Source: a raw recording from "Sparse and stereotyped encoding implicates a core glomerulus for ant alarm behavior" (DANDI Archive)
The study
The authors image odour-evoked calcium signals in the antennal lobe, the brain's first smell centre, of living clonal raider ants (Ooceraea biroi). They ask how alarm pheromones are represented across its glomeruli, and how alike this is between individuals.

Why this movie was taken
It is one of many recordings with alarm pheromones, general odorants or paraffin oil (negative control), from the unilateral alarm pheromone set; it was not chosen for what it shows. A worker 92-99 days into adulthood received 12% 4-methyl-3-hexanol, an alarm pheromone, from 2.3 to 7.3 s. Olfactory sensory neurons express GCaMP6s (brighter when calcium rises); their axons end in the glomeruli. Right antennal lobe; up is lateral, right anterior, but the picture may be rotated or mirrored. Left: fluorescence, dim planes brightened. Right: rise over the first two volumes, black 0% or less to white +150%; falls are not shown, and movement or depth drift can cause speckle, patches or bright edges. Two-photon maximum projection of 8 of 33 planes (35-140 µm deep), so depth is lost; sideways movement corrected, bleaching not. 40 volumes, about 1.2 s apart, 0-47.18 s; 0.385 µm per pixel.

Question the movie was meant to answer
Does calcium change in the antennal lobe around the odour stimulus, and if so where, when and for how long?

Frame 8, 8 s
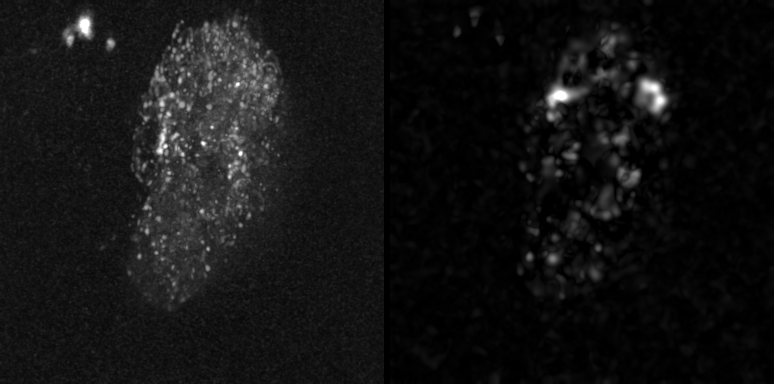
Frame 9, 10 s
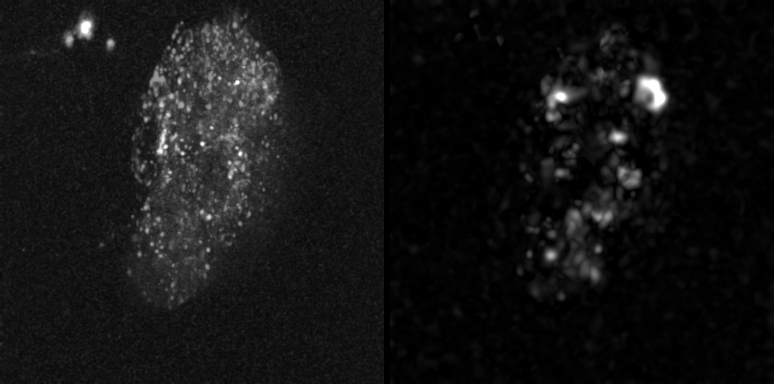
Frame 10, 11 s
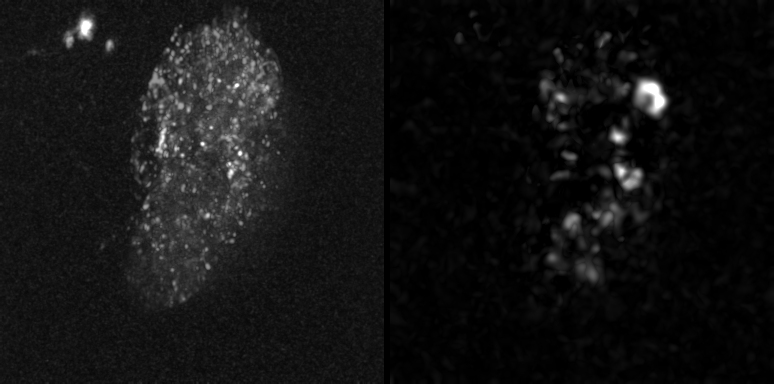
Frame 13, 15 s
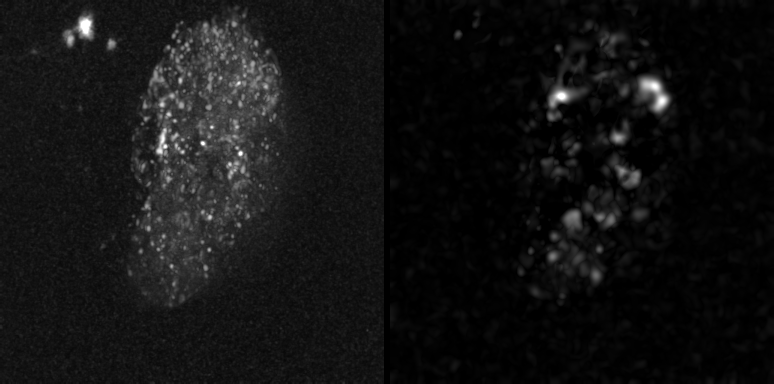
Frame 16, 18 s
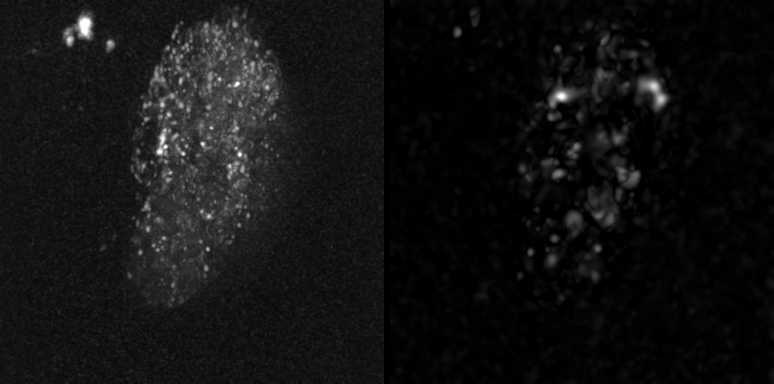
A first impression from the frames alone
Strongest sensory input starts about 5 s after valve opening, peaks after closure and outlasts the odour by roughly 20 s. Seen: the C is absent at 6 s, faint at 7 s, very strong at 8 s, maximal near 10 s, then dims in place until about 30 s. The notes say it began before closure (7.3 s), so an odour-off response was unlikely. That is weaker than stated: the faint frame falls almost exactly at closure and a volume takes about 1.2 s, so its planes could have been scanned just after closure. An offset or rebound response, slow odour arrival, or a slowly recruited receptor therefore all remain open. GCaMP6s is slow, but a tail of about 20 s is long for indicator decay alone, so lingering odour, sustained firing or slow calcium clearance is probably involved. The notes report the same timing in two other trials of this ant, which argues against chance movement.

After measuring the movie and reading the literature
Late, lingering smell signal probably reflects odour delivery
In six of six recordings from four ants, the brightest smell-input spot lit up about four to six seconds after the nominal start of the odour and faded over tens of seconds, a timing most easily explained by late arrival and slow clearing of the odour, although the odour itself was never measured in these recordings.

What is missing comes first: no odour trace, paraffin-oil trial or varied pulse length was available, and the original 2023 paper was not open. The timing is seen; its cause is inferred.

The C-shaped unit is a real rise in sensory-axon calcium. It is flat through frame 6, up 28% at frame 7, 125% at frame 8 and near its maximum at frame 9 (9.7 s), then fades with a fitted constant near 12 s. Clipping inflates that duration; unsaturated rim pixels share the onset and peak but are below half by about 15-16 s. Raw fluorescence confirms the rise, yet is nearly back to baseline by 17-21 s, so the later tail in this movie rests on the dF/F panel; two other ants show it plainly in raw fluorescence.

A C-like unit rises late in 6 of 6 movies from four ants. In the three other ants, 13 of 13 steady units begin at frames 7-9, as a late stimulus would give. The archive puts the trigger at 3 s. The same laboratory's follow-up describes a 3 s delay through the vials, treats frames 1-5 as pre-response and frames 9-14 as peak. If that delay follows the trigger, odour was present from about 6 to 11 s and the response peaked during it.

Evidence against a pure delivery account comes from the main ant. Over its three movies 6 of 14 steady unit-traces begin at frames 5-6, two at frame 5, too early for odour at 6 s. A unit on the opposite margin precedes the C in 3 of 3 movies. At 12% plane order within a volume could explain the gap; at 48% about 1 s remains. The margin unit is jumpy and the order was found in one ant only, so glomerulus-specific latency is possible but unproven.

An odour-off response is unlikely, chiefly because ant 4 at 48% was already rising in frame 6; that is one movie of six.

Display effects: the right panel takes the largest dF/F among 8 planes against two baseline volumes. This favours positive speckle, clips the peak, mixes planes scanned up to 1.2 s apart and could create the frame-5 spots. It would not create a smooth late rise also seen in raw fluorescence in 6 of 6 movies.

Slow delivery has precedent, mostly on shorter time scales, but prolonged axonal calcium also occurs under sharp pulses, so odour, neurons and indicator may share the tail. The observation stands; it is most probably ordinary for this rig, and the laboratory's own windows already allow for it.

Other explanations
1) Glomerulus-specific slow recruitment or threshold on a rising odour as main cause of the C's lag (about 25%; a contribution is likely). For: in 3 of 3 movies of this ant an opposite-margin unit begins at frame 6 and the C at frame 8, in the raw panel too; at 48% a smooth second unit (159,209) also begins at frame 6. Half-rise gap 5.8 vs 8.0 s at 48%; planes of one volume differ by less than 1.2 s, so about 1 s remains there. At 12% the gap (6.7 vs 7.8 s; 7.3 vs 7.9 s) could be plane order alone. Against: 0 of 13 units in the other three ants begin before frame 7; the margin unit is jumpy (mean step 15-32% of its level); the C was not earlier at 48% than at 12%, and was weaker. 2) Odour-off or rebound response (about 4%). Against: ant 4 at 48% was up 39% in frame 6 and 222% in frame 7. This is 1 of 6 movies; the other five, main movie included, do not exclude it on timing, and if the true pulse ended near 11 s the question disappears. 3) Sustained firing or slow calcium clearance as cause of the tail: not separable from lingering odour. 4) Movement or depth drift making the C (under 2%): fixed, smooth, raw panel agrees, 6 of 6 repeats. It remains possible for the jumpy margin unit and the frame-5 spots. 5) Valve or solvent response: no control, unlikely because few units respond.

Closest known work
Nearest: PMC11265976 (opened): same group, species, indicator and odour-delivery design; its analysis windows match the timing here. Left over: no comment found on the lag, or on units of one ant starting at different frames. PMC11449909 (opened): moth and fly ORN spikes; a 15 cm tube slowed odour pulses and most previously reported sustained moth responses are attributed to delivery. Limits: its effects are mostly far shorter than tens of seconds, part of the slow linalool trace came from the detector itself, and some sustained firing (up to 15 min) was judged physiological. PMC5960692 (opened): fly ORN axon calcium is often prolonged after nearly rectangular, detector-checked pulses, so the tail need not be delivery. PMC2841603 (opened): Camponotus fellah projection neurons, some glomeruli peak several hundred ms after odour end and return over seconds; different cells, much shorter lag; peak times differ among glomeruli. PMC3499765 (opened): receptor-specific OSN dynamics on sub-second to 2 s scale. PMC3121771 and PMC13733831 opened: nothing relevant found.

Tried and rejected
Sideways movement as the cause (shifts 0.4 px or less; depth drift is not measured by this). Repeated frames (none). Clipping as the cause of the late onset or peak (rim pixels agree); clipping does inflate the duration. Common latency for all units: rejected for the main ant by the census run at the check stage, held in the other three ants. Concentration-dependent latency of the C: none seen in the same ant. A second unit half-rises at 6.6 s at 48% but 9.2-10.2 s at 12%; one 48% trial, uncertain match, trial order unknown, so not built on. The census sets aside 3 unsteady units and relies on a 25% threshold.

